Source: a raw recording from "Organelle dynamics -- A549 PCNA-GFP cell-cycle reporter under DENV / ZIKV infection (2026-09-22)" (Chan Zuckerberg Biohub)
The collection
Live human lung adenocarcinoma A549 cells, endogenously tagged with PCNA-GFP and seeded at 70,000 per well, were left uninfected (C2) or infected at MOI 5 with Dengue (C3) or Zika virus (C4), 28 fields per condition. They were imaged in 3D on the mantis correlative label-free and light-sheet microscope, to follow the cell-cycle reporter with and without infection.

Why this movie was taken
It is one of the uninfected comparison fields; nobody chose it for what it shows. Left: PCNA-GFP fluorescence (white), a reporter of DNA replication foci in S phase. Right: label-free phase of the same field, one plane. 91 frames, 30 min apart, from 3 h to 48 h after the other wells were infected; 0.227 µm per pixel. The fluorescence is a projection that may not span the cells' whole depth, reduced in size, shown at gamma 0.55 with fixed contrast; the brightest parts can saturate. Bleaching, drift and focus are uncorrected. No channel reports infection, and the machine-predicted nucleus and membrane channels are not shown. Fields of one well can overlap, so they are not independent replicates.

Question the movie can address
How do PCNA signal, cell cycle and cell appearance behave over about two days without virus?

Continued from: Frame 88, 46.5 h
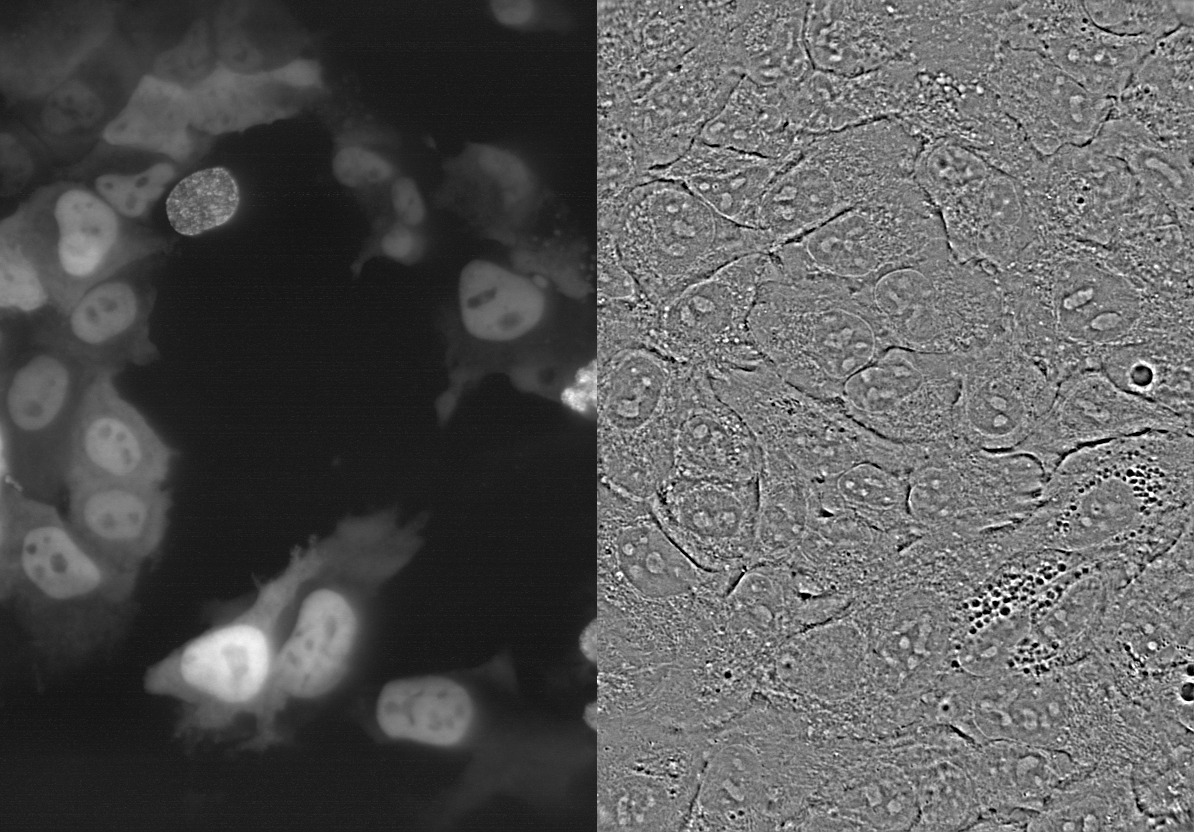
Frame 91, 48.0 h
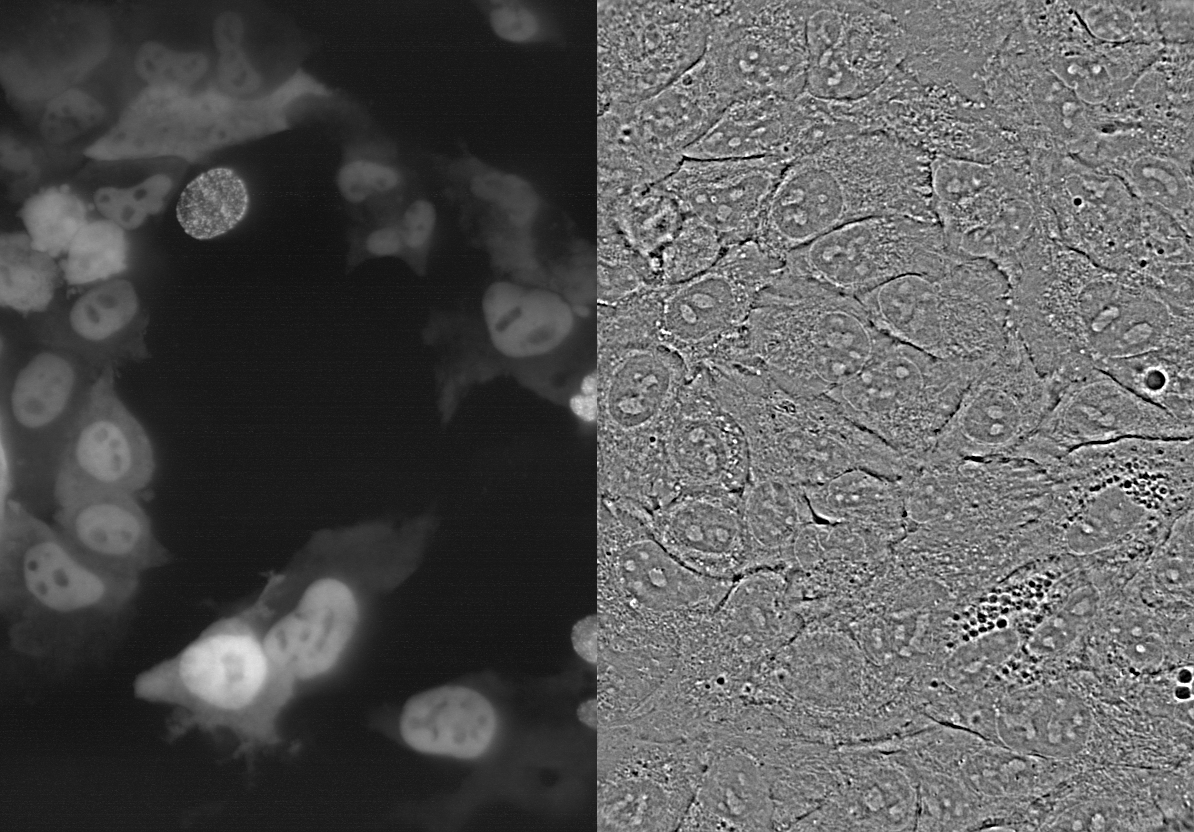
Another cluster cell passes through mitosis within about an hour. Its PCNA is still confined to a smooth, indented nucleus at 47.0 h, but by 47.5 h it fills a rounded cell crossed by a faint band, probably the chromosomes, so the envelope has broken down. At 48.0 h two blebbing daughters lie side by side. This is the nucleus that lost its foci by 45.5 h, so its G2 lasted about 1.5 to 2.5 h. The cell beside them at the left edge, diffuse in PCNA since 46.5 h, also blebs and may be respreading after its own division.

The last cluster nucleus in S still carries discrete foci at least 11 h after starting. Three daughters never began: one from the bilobed cell, one from the second nucleus and one from the close pair have shown no foci for about 32 to 38 h since birth, while sisters of two of them entered S. They have probably left the cycle, as about a fifth of A549 cells do after mitosis in other work, with p21 holding CDK2 activity down (PMC11876327).

The irregular-nucleus cell's progeny keep their small, uneven nuclear profiles, which fits lasting missegregation better than slow reassembly. The lowest nucleus stays intact and undivided about 11 h after its last faint foci, so an arrest is likely but its stage is unproven.

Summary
These A549 cells cycle out of step, and PCNA traces each cycle by loading at replication forks, releasing when they finish, and spreading through the cell when the nuclear envelope breaks down. At 3.0 h many nuclei were already in S phase. Foci typically coarsened, then collapsed within about 0.5 to 1.5 h, leaving smooth nuclei. Mitosis usually followed 0.5 to 4 h later, and daughters re-imported PCNA over the next hours. A first wave of divisions ran from about 7 to 18 h, including the giant cell at 14 to 15 h. Their daughters entered S from about 21 h, and eight S phases seen from start to finish lasted about 13 to 17 h. Further divisions ran from 38 to 48 h. G1 varied most: about 6 to 7 h in the daughters of the giant and topmost cells, 13 to 21 h in others, and more than 32 h in three daughters that never entered S. Weakly tagged cells also divided, and spreading and migrating cells reduced the open substrate from about a quarter of the field at 3 h to less than 1% by 37 h. The lowest cell was another exception: it was speckled from about 8 h, faded slowly until about 37 h and never divided.

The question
The movie answers it well for individual cells. Without virus, most trackable cells kept replicating and dividing, and cells in S remained at 13.0, 29.0, 38.5 and 48.0 h. The focal-to-smooth-to-diffuse sequence is clear at 5.0 to 7.5 h (left-edge cell), 11.0 to 15.0 h (giant cell) and 34.5 to 38.5 h (broad, flat cell). Some lineages can be followed from one division to the next: about 24 h for the giant cell's daughter, 31.5 h for the second nucleus's daughter and 35 h for the left-edge cell's daughter. In phase, cells rounded, respread and formed a continuous layer, with no widespread death visible. Other lineages left the field, and uncorrected bleaching makes late dimming unreliable. One field with few bright cells cannot give population rates, and it says nothing about infection.

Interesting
1. The lowest nucleus carried foci for nearly 30 h. They never gathered into late-S clusters or collapsed; they faded while the nucleus enlarged, and it did not divide in the next 11 h. This could be slow or incomplete replication ending in arrest. The fading is clear and not due to saturation; the cause is a guess. DNA content, EdU, γH2AX, p21 and cyclin B1 staining would test it.

2. Sisters made opposite choices. One daughter of the second nucleus entered S at 24.0 h and divided at 41.0 h, while the other stayed smooth to 48.0 h; sisters from the close pair also parted. In other work, about a fifth of A549 cells leave mitosis with low CDK2 activity through p21 (PMC11876327). That is a likely cause here, but crowding could contribute. A CDK2 reporter with p21 staining would test it.

3. The irregular nucleus was already lobed when it formed after the 17.5 h mitosis. It replicated, divided unequally around 41 h, and left about three small nuclear profiles to 48.0 h, with no clear nucleus in the other body. This suggests repeated missegregation, with moderate confidence because overlapping cells could look similar. A histone marker with 3D imaging, then lamin and centromere staining, would distinguish these.

4. Dark, round vesicles accumulated in a few weakly tagged cells, mainly from about 31 to 40 h, and persisted to 48.0 h. They look darker than the surrounding cytoplasm while nucleoli look bright, which favours fluid-filled vacuoles over lipid droplets, although focus can invert contrast in one phase plane. Similar vesicles appear in another uninfected field, so they are not a sign of infection by themselves. Neutral-lipid and lysosomal dyes would identify them.

